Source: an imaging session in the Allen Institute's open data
# At the top of visual cortex, one flick of the eye changes which cells answer

A mouse is running steadily past a screen that shows the same twelve photographs over and over. In its visual cortex the same few cells answer each photograph on each pass. Thirty-seven seconds in, its eye jumps about 8° sideways. Cells that had been nearly silent start answering on every pass, and others drop out. When the eye comes back, so do the original cells. When it jumps again, the newcomers return.

The animal made such events easy to find. It ran for 87% of the hour, covering about 850 m on the spot, but broke stride hundreds of times, and its eye usually jumped when it did. The session shows a thin sheet of cortex that is sparse, dependable and closely tied to the image on the retina. Some of what looks like unreliability, drift or an effect of running turns out to be the eye.

## The tissue and the experiment

Primary visual cortex receives the retina's signals through the thalamus, mainly in its middle layer. Excitatory cells in layers 2 and 3 combine that input with signals from their neighbours and from higher areas, and pass the result on. This recording covers their uppermost edge, 50 to 130 µm below the surface, where the nearly cell-free layer 1 gives way to layer 2. Other work finds that superficial cells respond to gratings less often and more weakly than deeper ones (O'Herron and colleagues, 2020).

The mouse was a 97-day-old male whose excitatory neurons made the calcium indicator GCaMP6s. It was head-fixed and had no task. Six planes were each imaged six times a second. Counting cells seen in several planes only once, 674 had clear calcium transients, and 87% of these lay in the three deepest planes. "Activity" here means firing inferred from those transients, after removing the glow of surrounding fibres. Isolated spikes were probably often missed, and silent cells go uncounted.

The screen showed drifting gratings, either full-screen or in a 30° patch. It also showed scattered small bright and dark squares, photographs changing three times a second, a repeated 30-second film, and five minutes of plain grey. Of these active cells, 60% were tuned to gratings, 57% distinguished photographs and 68% followed the film. The squares revealed a receptive field, the spot on the screen that drives a cell, in 38%. In all, 97% did at least one of these things.

## The eye chooses the cells

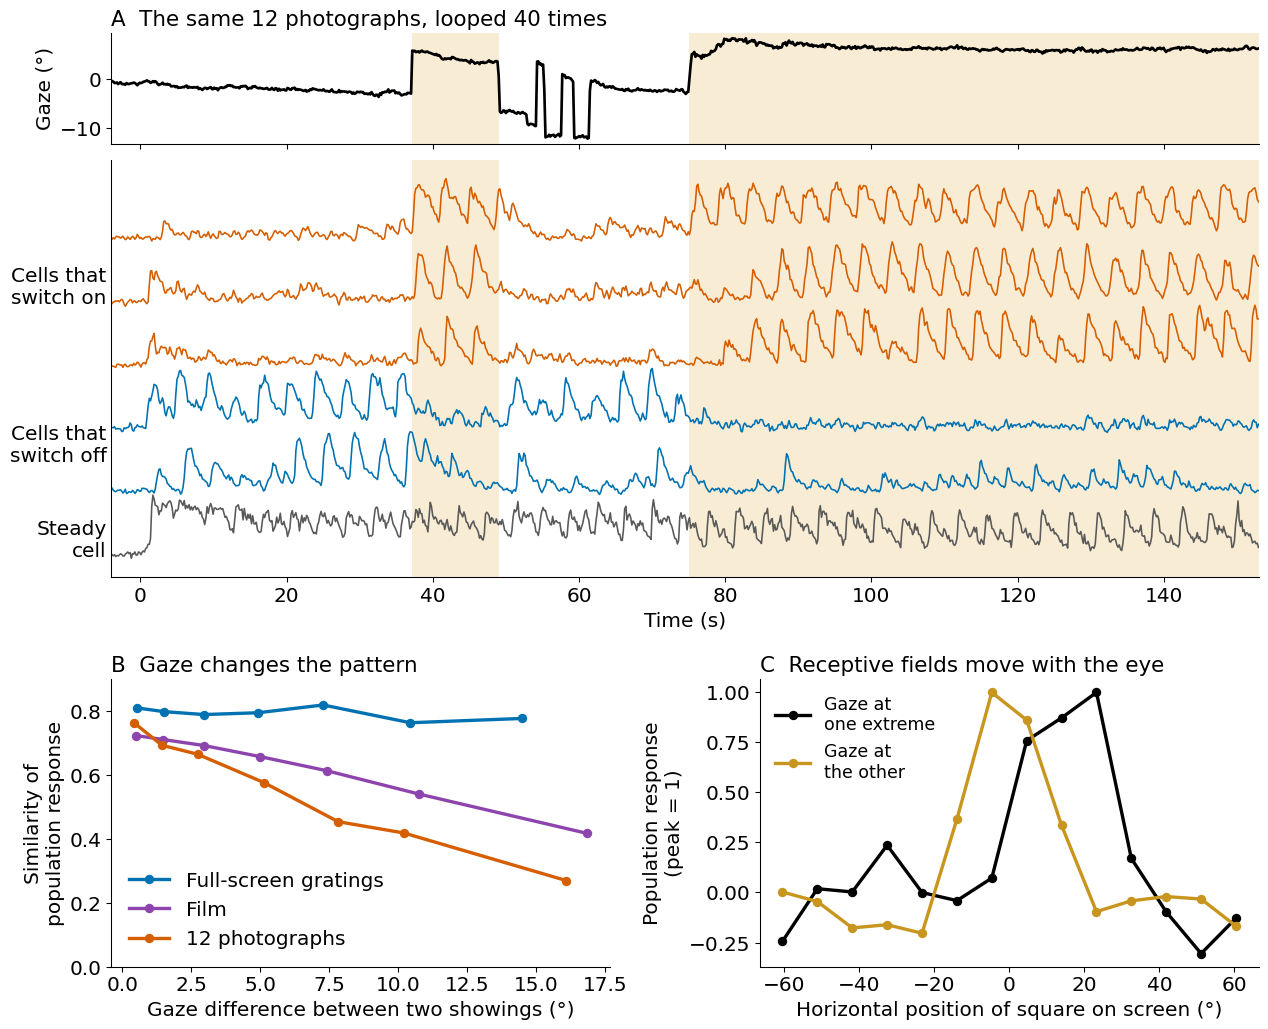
**1. An 8° shift of gaze replaces nearly half of the cells answering a photograph.** In the twelve-photograph loop, the eye spent most of its time at two positions 8° apart (panel A, white and shaded). A cell that answered a photograph on some passes also answered it on others about 78% of the time if the eye stayed put. At the other eye position it did so only 42–48% of the time. Of 168 clearly responsive cells, 101 changed their response to some photograph at least twofold. Gains and losses were about equally common.

The population's pattern changed in step with gaze (panel B). Two showings of one photograph evoked patterns that correlated at 0.75 when gaze matched within 2°, and at 0.37 when it differed by more than 9°. Different photographs gave 0.09, so the picture's identity was weakened but not lost. The film showed the same fall, from 0.72 to 0.48, as did a set of 118 photographs, from 0.64 to 0.40.

Time and pupil size also changed during the loop, but they fit the switching less well. Showings more than a minute apart with matched gaze were more alike (0.67) than showings under 12 seconds apart with gaze over 6° apart (0.46). The effect remained when the mouse was running on both occasions. Movement of the tissue is unlikely too, since the resting brightness of silent cells typically differed by only about 1% between the two positions.

The probable mechanism is simple. Receptive fields are fixed to the retina, so they travel over the screen with the eye. The population's field moved about 15° horizontally between the extremes of gaze (panel C), and about 1° vertically. That displacement supplies the degree scale used here. Individual fields were small, typically showing only one or two effective squares, each about 9° wide. An ordinary eye movement therefore hands each cell a different piece of the photograph. A full-screen drifting grating offers much the same thing everywhere, and its pattern hardly depended on gaze (0.81 against 0.77).

## Legs, eye and cortex at a stop

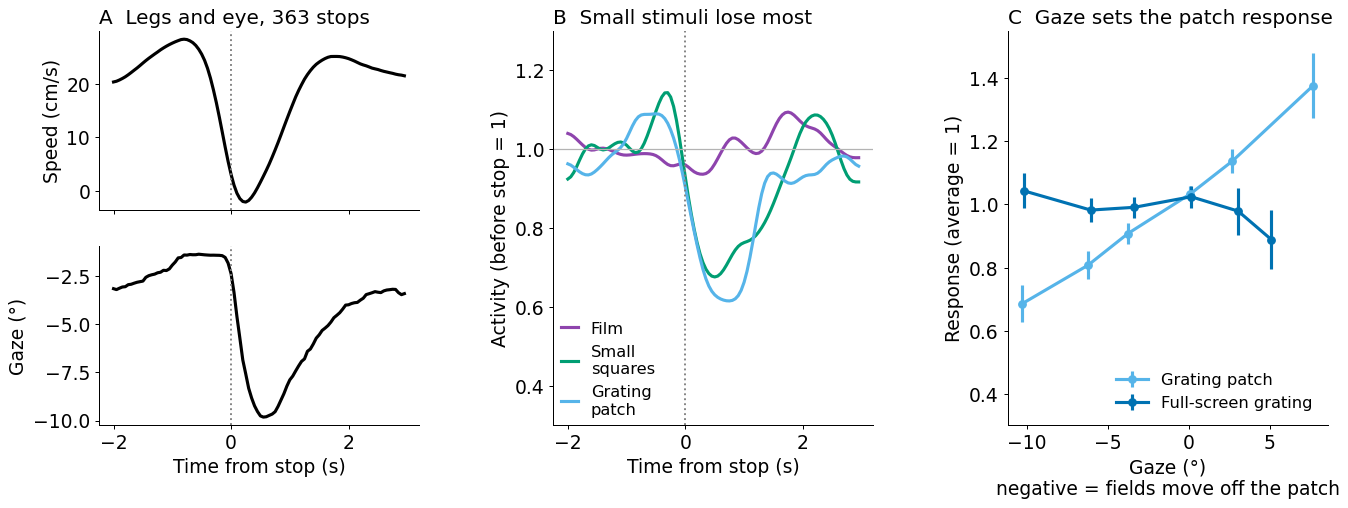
**2. Stops and eye movements form one act, and these cells give little warning of it.** The mouse ran at a median 29 cm/s and made 363 brief stops, typically 0.8 seconds long. It also made 722 saccades, or rapid eye jumps, with a median size of 11°. At 77% of stops the eye jumped in one particular direction, against 14% expected by chance. It jumped the opposite way at only two stops. The jump came about 0.15 seconds after the halt, and at 53% of restarts the eye jumped back (panel A).

Saccades in head-fixed mice are known to accompany attempts to turn the head (Meyer, O'Keefe and Poort, 2020). A reasonable guess is that this mouse kept braking to turn or shift its posture to one side. Head forces were not measured.

The cells mostly followed this act. Between 1.3 and 0.2 seconds before a stop, their joint activity distinguished it from continued running with a score of only about 0.6, where 0.5 is chance and 1 is perfect, and by the end of that interval the mouse was already slowing. A still earlier interval gave a marginal 0.56. Just after the stop, when the retinal image had usually jumped too, the score was 0.94. This layer shows no clear sign of a command to brake.

**3. A stop weakens responses to small stimuli, partly through the eye.** During brief stops, activity fell by 41% with the grating patch on the screen and by 32% with the small squares. It barely changed with the film (panel B). With full-screen gratings it did not fall, rising by an uncertain 11%. The pupil's area changed by only about 2% and then grew slightly, so a general loss of arousal is a poor explanation.

For the patch, geometry explains about half of the loss. The receptive fields lay, on average, about 10° to one side of its centre, and the saccade at a stop carried them further off. Even in uninterrupted running, the patch response changed by 3% per degree of gaze. The full-screen response showed no such dependence (panel C). The third of mapped cells nearest the patch centre changed by about 1% per degree, and the furthest third by 6%, as expected if their fields were crossing its edge.

Geometry cannot explain the squares. They appeared all over the screen, and their loss remained after allowing for gaze. Something else weakens the response to small stimuli within a second of stopping. One candidate is the class of inhibitory cells called VIP cells, which inhibit other inhibitory cells and answer small stimuli more strongly during running (Dipoppa and colleagues, 2018). Suppression around the saccade is another, although the few saccades made while running brought no such loss. Earlier work found that running reduces the suppression caused by large stimuli (Ayaz and colleagues, 2013), which would predict the greatest loss for large stimuli, the reverse of what happened here.

True rest looked different. In the four rests longer than 15 seconds, the pupil's area shrank by 25–37%, and activity fell to 52–93% of its usual level even with full-screen stimuli. Four rests are few, and gaze moved in these too, but they suggest that a pause and a rest are different states for this circuit.

## Each kind of stimulus has its own cast

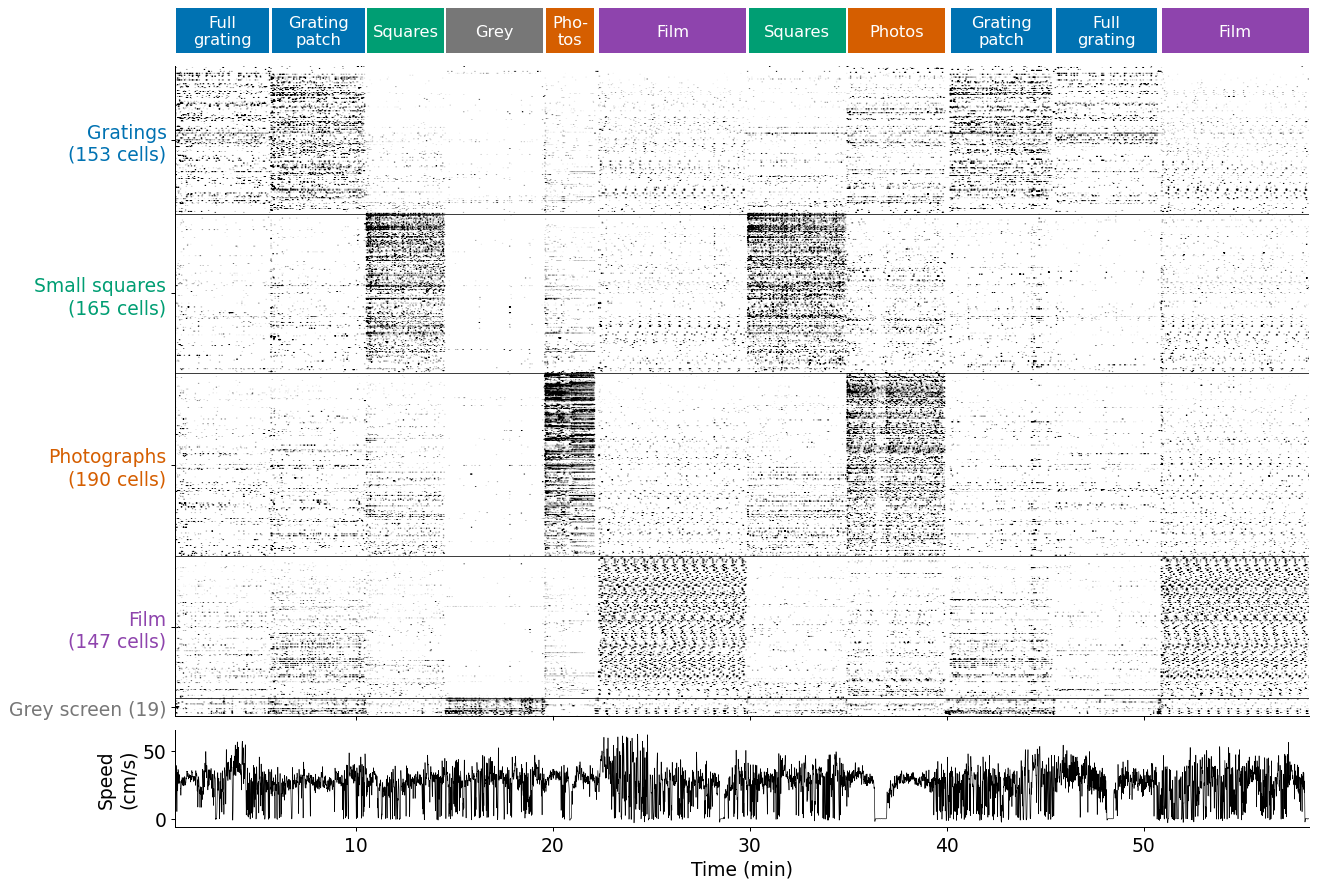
**4. Gratings, squares, photographs and film are carried mostly by different cells.** Each row in the figure is a cell, dark when active, grouped by its favourite stimulus in the first round of presentations, which ends at minute 30. The second round shows whether the preference lasts. It did in 74% of cells, against 25% by chance, and the four groups were of similar size.

Ranking the cells by activity gave much the same order when a kind of stimulus came back, with correlations of 0.64 to 0.85. Between kinds the correlations ran from −0.20 to 0.28, highest for the two moving stimuli, gratings and film. There was thus little sign of a single set of busy cells that answers everything.

The surprise is the split between photographs and film. Both show natural scenes, yet their rankings were slightly opposed, at about −0.14. Of the most active tenth of cells for one, no more than 4% were in the most active tenth for the other, against 28% for gratings and film. The photograph cells were not merely attached to particular pictures: the ranking from the twelve-picture loop predicted the ranking for 103 other photographs at 0.57. The ranking for the first half of the film only weakly predicted that for the second (0.17), so film cells prefer particular moments more than film as such.

The groups are strong biases and not sealed classes. Some 79% of cells carried detectable information about at least two kinds of stimulus, although only 8% did so for all four. They were also thoroughly intermingled. A cell's nearest neighbours shared its favourite 26% of the time, the chance rate, and the mixture did not change detectably with depth.

A plausible mechanism is a high firing threshold acting on inputs with different preferences for size and timing. Photograph cells may need an abrupt change over a wide area, square cells an isolated spot with a quiet surround, and film cells a particular movement. This is a guess, since the session did not vary those properties separately.

## What keeps the layer quiet

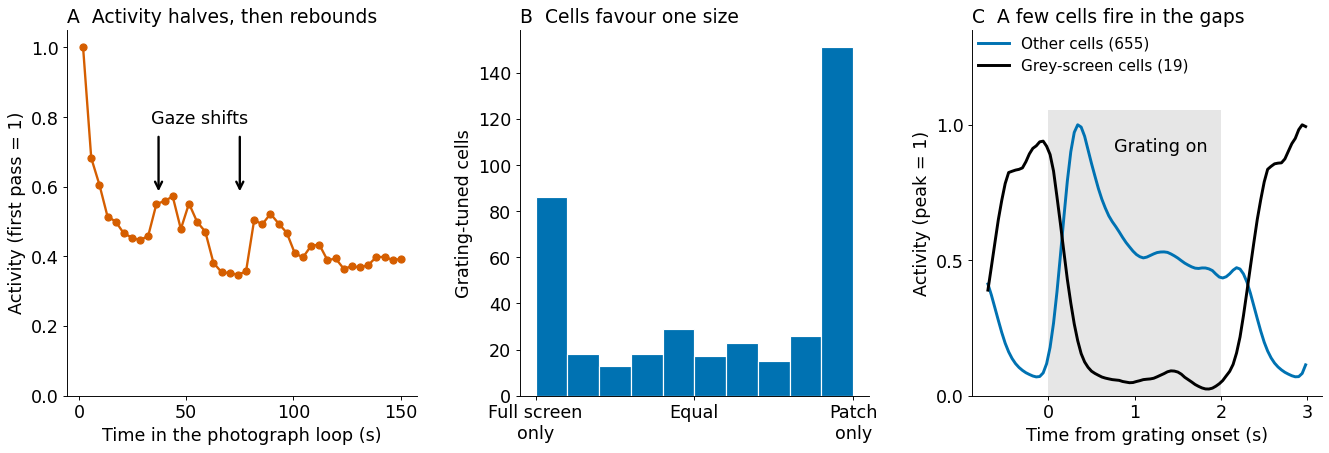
**5. Continued stimulation thins out the responders, even when no picture repeats.** All ten stimulus blocks began with a surge. Activity in the first six seconds was about twice its level a minute later, with no matching change in running speed.

The photograph loop shows the decline while gaze and running were steady (panel A). Activity settled at 46% of its first-pass value, with a time constant of about five seconds. The number of cells answering each photograph fell from 71 to 33, while the average response of those still answering stayed about the same. After the two gaze shifts shaded in the first figure, activity rebounded by 25% and 43%. The second shift coincided with a six-second stop, but the first came in full stride.

Most of the decline did not need repetition. During the first run through the 118 photographs, each different from all before it, activity fell to about 60% within half a minute. The loop's fall was faster and deeper, perhaps because it repeated, or because it followed five minutes of grey.

A single preceding grating of the same orientation reduced the next response by only about 8%, with a plausible range of 1–16%. Full-screen gratings evoked 39% less activity on their return some 45 minutes later, but they then directly followed five minutes of the patch, and the pupil was smaller. The film's response held steady across its two blocks.

The decline within blocks probably reflects adaptation that builds over many stimuli, through weakening synapses or growing inhibition, until weakly driven cells fall below threshold. The rebounds suggest that it belongs partly to the inputs in use, so that moving the eye recruits fresh ones. With only two clear examples, that remains tentative.

**6. A small grating drives the layer about twice as hard as a full-screen one.** The patch evoked 2.1 times the activity of the full screen, or 1.7 times counting fainter events, despite being off-centre for many cells. Among 396 grating-tuned cells, 50% responded at least twice as strongly to the patch and 31% at least twice as strongly to the full screen (panel B). The preferred size was the same in both rounds for 81% of them. The two peaks look all-or-none partly because weak responses go undetected; with fainter events counted, only the patch peak remains.

Position explains part of this division. Among cells mapped nearest the patch centre, 62% favoured the patch and 17% the full screen. Among those furthest out, the shares were 41% and 42%. Many apparent lovers of large stimuli were probably just missed by the patch.

The patch's advantage is the mark of surround suppression, in which stimulating the region around a receptive field inhibits the cell. In other work, somatostatin-containing inhibitory cells pool excitation from across layers 2 and 3 and help to produce it (Adesnik and colleagues, 2012, reviewed by Barker and Baier, 2013). They were not recorded here. The suppression stayed strong in an animal that ran almost continuously, although running is known to weaken it.

**7. Without a pattern to look at, the layer falls quiet, except for 19 cells.** Even during stimulation, the median cell produced only 2.7 clear calcium events a minute, or 13 counting fainter ones, which include more noise. The typical clear event raised fluorescence by about 35%, while the largest one in a hundred raised it by more than 300%, presumably through long bursts of spikes. A photograph from the large set activated about 4% of cells. For each kind of stimulus, 6–8% of cells supplied half of all the activity, or 10–16% with the fainter events.

On the grey screen, 75% of cells produced no clear event in five minutes, although the mouse ran as fast as ever. Running alone does not make most of these cells fire detectably. The pupil was smaller during this period, but the layer was also quiet in blank trials between gratings, when the pupil was wide.

Nineteen cells, 2.8% of the population, did the reverse. They were about four times as active on grey as during stimulation, and supplied 85% of the activity in the grey period that singled them out. Such cells also supplied about half or more in other grey intervals. With fainter events counted, the 85% becomes 28%, still ten times their share of the population. Full-screen gratings cut their activity to 3% of its grey-screen level, and the patch cut it to 21%. They resumed about 0.4 seconds after a grating ended, so they filled the gaps between stimuli (panel C).

Such "suppressed-by-contrast" cells have long been reported at 1–5% of visual neurons, and in this cortex many are VIP inhibitory cells (Millman and colleagues, 2020). Here they appear in a mouse line that labels excitatory cells. They might inherit the signal from similar cells in the retina and thalamus, or be steadily driven cells that visually evoked inhibition shuts off. Either way, much of the large-event "spontaneous" activity in this tissue came from a small group that may be signalling a blank scene.

## What the circuit appears to do

In this one mouse, during one hour, the top of layer 2 reported what lay on a small part of the retina, using a few percent of its cells at a time. It favoured small over full-screen gratings, and the start of stimulation over its continuation. Different kinds of scene drew on different, intermingled cells, and a small group took over when the scene was empty.

That selectivity makes the list of active cells very sensitive to gaze. Because this animal usually moved its eye when it broke stride, behaviour seems to have reached the cortex by two routes: through the brain's internal state, and through the retinal image itself. The gaze dependence follows from retinal geometry and should hold widely. The one-sided stopping habit may belong to this mouse alone, and the inhibitory mechanisms are borrowed from other experiments.

